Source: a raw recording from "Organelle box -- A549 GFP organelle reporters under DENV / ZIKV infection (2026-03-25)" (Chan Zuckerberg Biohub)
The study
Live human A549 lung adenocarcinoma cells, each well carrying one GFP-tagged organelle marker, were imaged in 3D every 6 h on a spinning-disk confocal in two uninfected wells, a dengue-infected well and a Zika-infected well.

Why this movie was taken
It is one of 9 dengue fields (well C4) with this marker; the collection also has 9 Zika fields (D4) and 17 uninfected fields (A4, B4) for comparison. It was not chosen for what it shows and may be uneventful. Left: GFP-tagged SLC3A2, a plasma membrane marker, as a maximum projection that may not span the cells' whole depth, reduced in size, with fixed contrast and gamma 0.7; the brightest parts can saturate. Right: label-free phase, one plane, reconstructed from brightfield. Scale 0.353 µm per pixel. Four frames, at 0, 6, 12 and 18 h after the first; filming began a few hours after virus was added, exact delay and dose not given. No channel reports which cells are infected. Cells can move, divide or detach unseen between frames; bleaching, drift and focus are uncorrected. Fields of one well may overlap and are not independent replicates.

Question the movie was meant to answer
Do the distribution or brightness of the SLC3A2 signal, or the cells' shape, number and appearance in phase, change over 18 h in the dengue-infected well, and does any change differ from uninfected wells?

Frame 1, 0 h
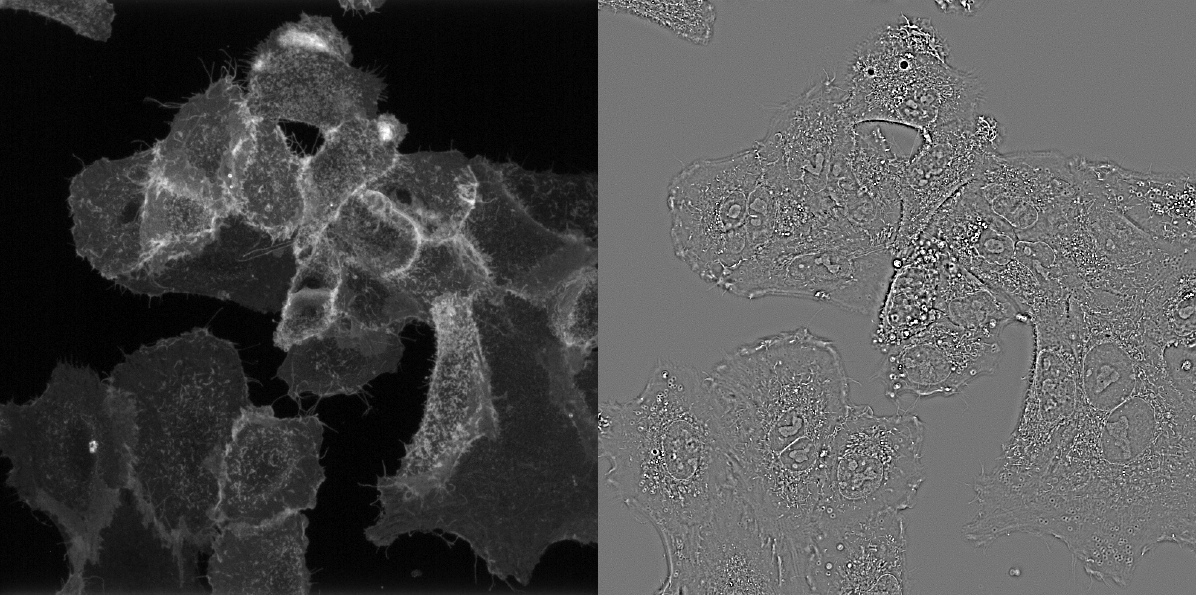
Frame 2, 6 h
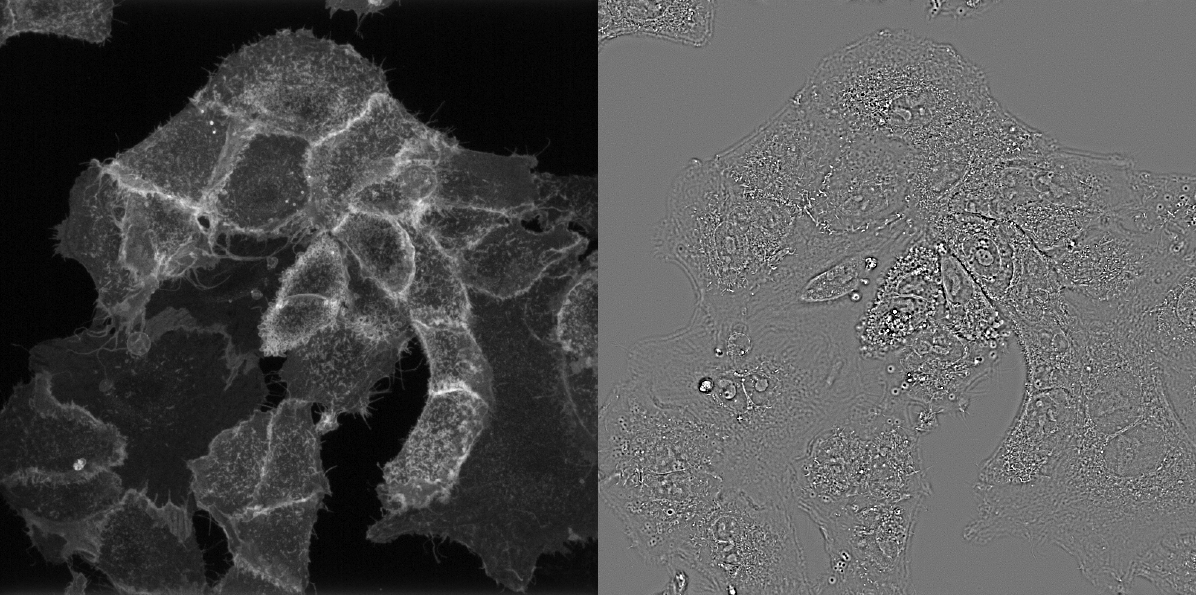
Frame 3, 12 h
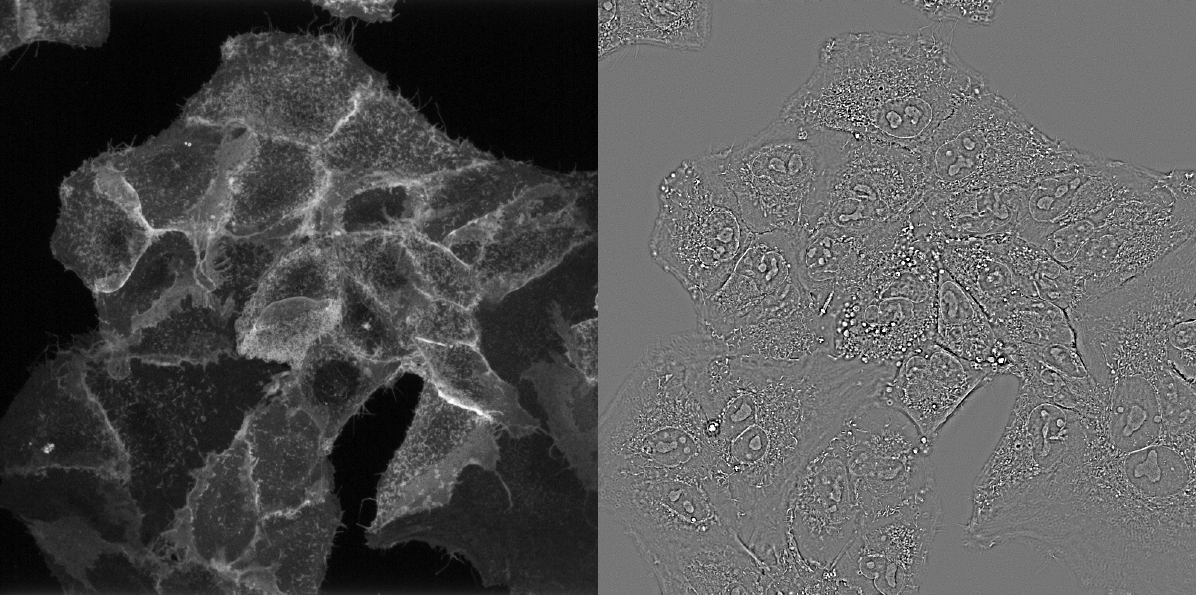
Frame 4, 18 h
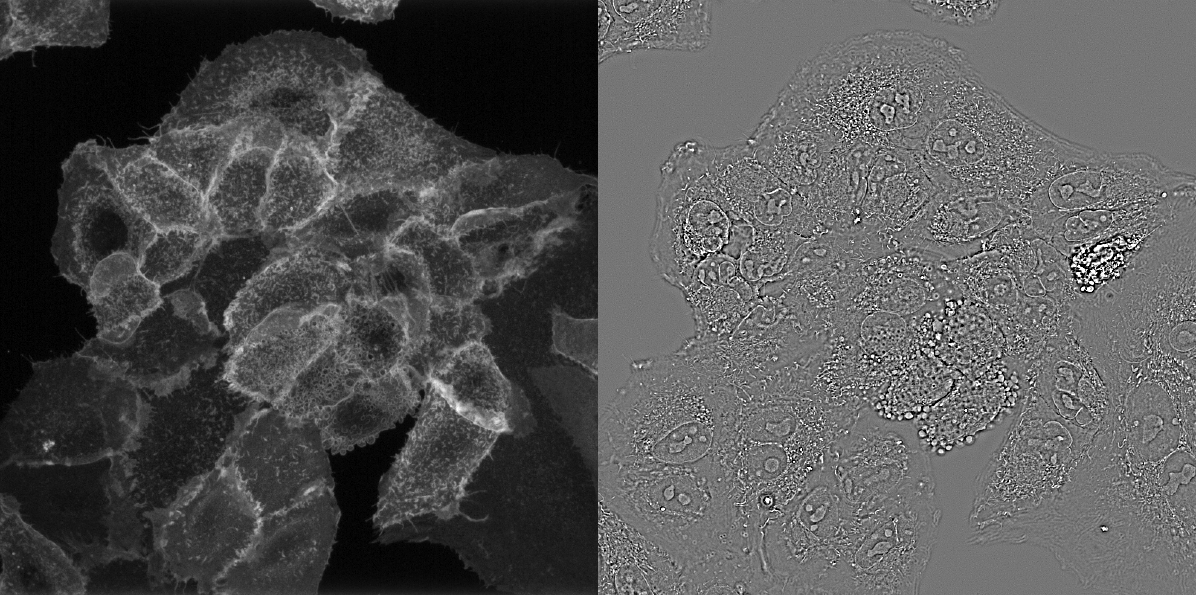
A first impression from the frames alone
SLC3A2 rings crowd the cytoplasm but thin out over the centre of one cell, so some may be internal vacuoles rather than blebs. At 18 h SLC3A2 outlines packed rings over these cells. In one cell the rings surround a darker central zone, probably over the nucleus, where they look sparser or fainter. Blebs on the cell top need not avoid the nucleus, whereas vacuoles or macropinosomes in the cytoplasm are displaced by it. The scalloped free edge still supports true blebs there, so two structures could coexist. Inference: some rings are plasma-membrane-derived vacuoles. Alternatively, the nuclear dome lies above the projected depth, or blebs form mainly at the periphery. If they are vacuoles, the cells are internalising surface membrane and its amino acid transporter in bulk, a different process from cortical blebbing.

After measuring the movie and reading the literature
Ring-covered cells are most likely blebbing, not swallowing membrane
Small rings of a surface protein crowd three cells in a dengue-treated well and look fainter over one cell's middle, but similar dark-centred, ring-edged cells occur without virus, and the rings are best read as bubbles on the cell surface rather than internal vacuoles, although no depth images were available to prove it.

The tests that would settle this, a z-stack, a fluid tracer and a surface dye, are not available. What follows rests on one maximum projection and one phase plane.

At 18 h three of three named cells carry SLC3A2 rings about 2 µm across. A strict closed-ring detector exceeds non-blebbing areas in two of the three (3.6 and 5.3 against 0.2-1.8 per 100 µm²; the third, 1.4, does not). One cell's middle is 3.8-fold dimmer. Whether rings are truly fewer there is not established: strict counts outward are 0, 3, 3, 6, and the detector is unreliable in dim zones. Rings are visible across much of the dark zone and in the lower cell's dark zone. Its nucleus cannot be outlined.

The first reader reasoned that surface blebs need not spare the nucleus, so sparing suggests internal vacuoles. Controls weaken that. Three of three uninfected blebbing cells measured are 2.6- to 6.4-fold dimmer in the middle. In one of them the dark disc lies over a nucleus that phase outlines, surrounded by a ring-packed annulus and edge blebs. A dimmer centre is therefore no marker of vacuoles. Fewer side walls over a flat top, or a cell top beyond the projected depth, could produce it; which one is inferred, not tested. Edge blebs occur in four of five movies opened, including both uninfected wells, so blebbing is not specific to dengue. Its frequency was not compared, and no uninfected region matched the middle cell's ring density.

In DENV_6 a patch of phase-dark vacuoles shows no matching SLC3A2 rings, although that patch is dim.

Evidence against my reading: face-ring lumens are phase-dark more often than edge blebs, 6 of 8 in the middle cell, which resembles the phase-picked vacuoles (7 of 8). Dark pits inside a neighbour's nuclear outline suggest surface relief out of focus can look dark too, but GFP does not match phase there. GFP/phase correlation in ring cells (z 2.2) is about that of quiet controls (z 2.1, 1.9).

The record reports none of this and has no paper. The nearest opened paper, PMC4807848, shows dense bleb coats with bare areas on rounded cells; spontaneous blebbing in untreated cultures is known (PMC10778383). What remains is a bleb coat outlined by SLC3A2-GFP, which is expected. I conclude blebs or related surface relief, about 80%; a minority of lined vacuoles stays possible, about 12%.

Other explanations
1. SLC3A2-lined vacuoles or invaginations form a real share of rings. For: dark lumens in 6 of 8 middle-cell picks and a weak lumen/phase correlation (r 0.14, z 2.2; dark-centre cell r 0.12, z 2.2). Against: two non-blebbing controls correlate almost as well (z 2.1, 1.9); visible rings in dark zones; DENV_6 vacuoles show no such rings. About 12%; highest for the middle cell.
2. Honeycomb of folds or gaps between blebs, lumens being medium. This is surface relief, included in the 80%; it explains dark lumens on faces. Not separable here.
3. Depth clipping of the maximum projection produces the dark centre. Compatible with blebs; could by itself produce the reported sparing. Not testable without z.
4. Dengue-specific effect. Against: edge blebs in both uninfected wells. Not excluded as a change in frequency or face density, which was not measured; infection state per cell is unknown.

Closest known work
Nearest: PMC4807848 (passages opened). Rounded CHO cells store excess surface in dense bleb-like protrusions that largely cover the cell but leave areas devoid of them. Same: dense bleb coat with bare patches. Differs: trypsin-rounded CHO cells, other markers, no virus. Left as new: only that SLC3A2-GFP outlines such structures in A549, which is expected of a surface protein.
PMC10778383 (passages opened): 0-5% of untreated HT1080 cells bleb spontaneously among non-blebbing neighbours. Differs in line and marker.
PMC13213987 (passages opened): inward membrane invaginations at bleb bases without endocytosis, so blebs and inward membrane can coexist; differs in proteins and cells.
PMC11542918 (passages opened): macropinocytosis-like plasma-membrane vacuoles in detached cells after actin depolymerisation; nearest precedent for the vacuole reading, but adherent cells under the drug did not form them.
Seen in search only: PMC7817837, PMC3009604.

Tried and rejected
Template-correlation ring finder missed most visible rings. Percentile ring score fired equally on quiet texture. Closed-ring detector is usable only at its strict threshold and not in dim zones, since it normalises to local brightness: its lenient setting gave 4.9-8.2 per 100 µm² on quiet areas and rings in a visually bare dark disc. Automatic phase polarity at a check's detections was null. Hand-picked polarity was few, not blind and mixed, including 3 of 6 for uninfected edge blebs. GFP/phase correlation did not separate ring cells from controls; a neighbouring nucleus gave a significant negative value (r -0.29, z -4.1), unexplained. Blebbing frequency per well not measured.

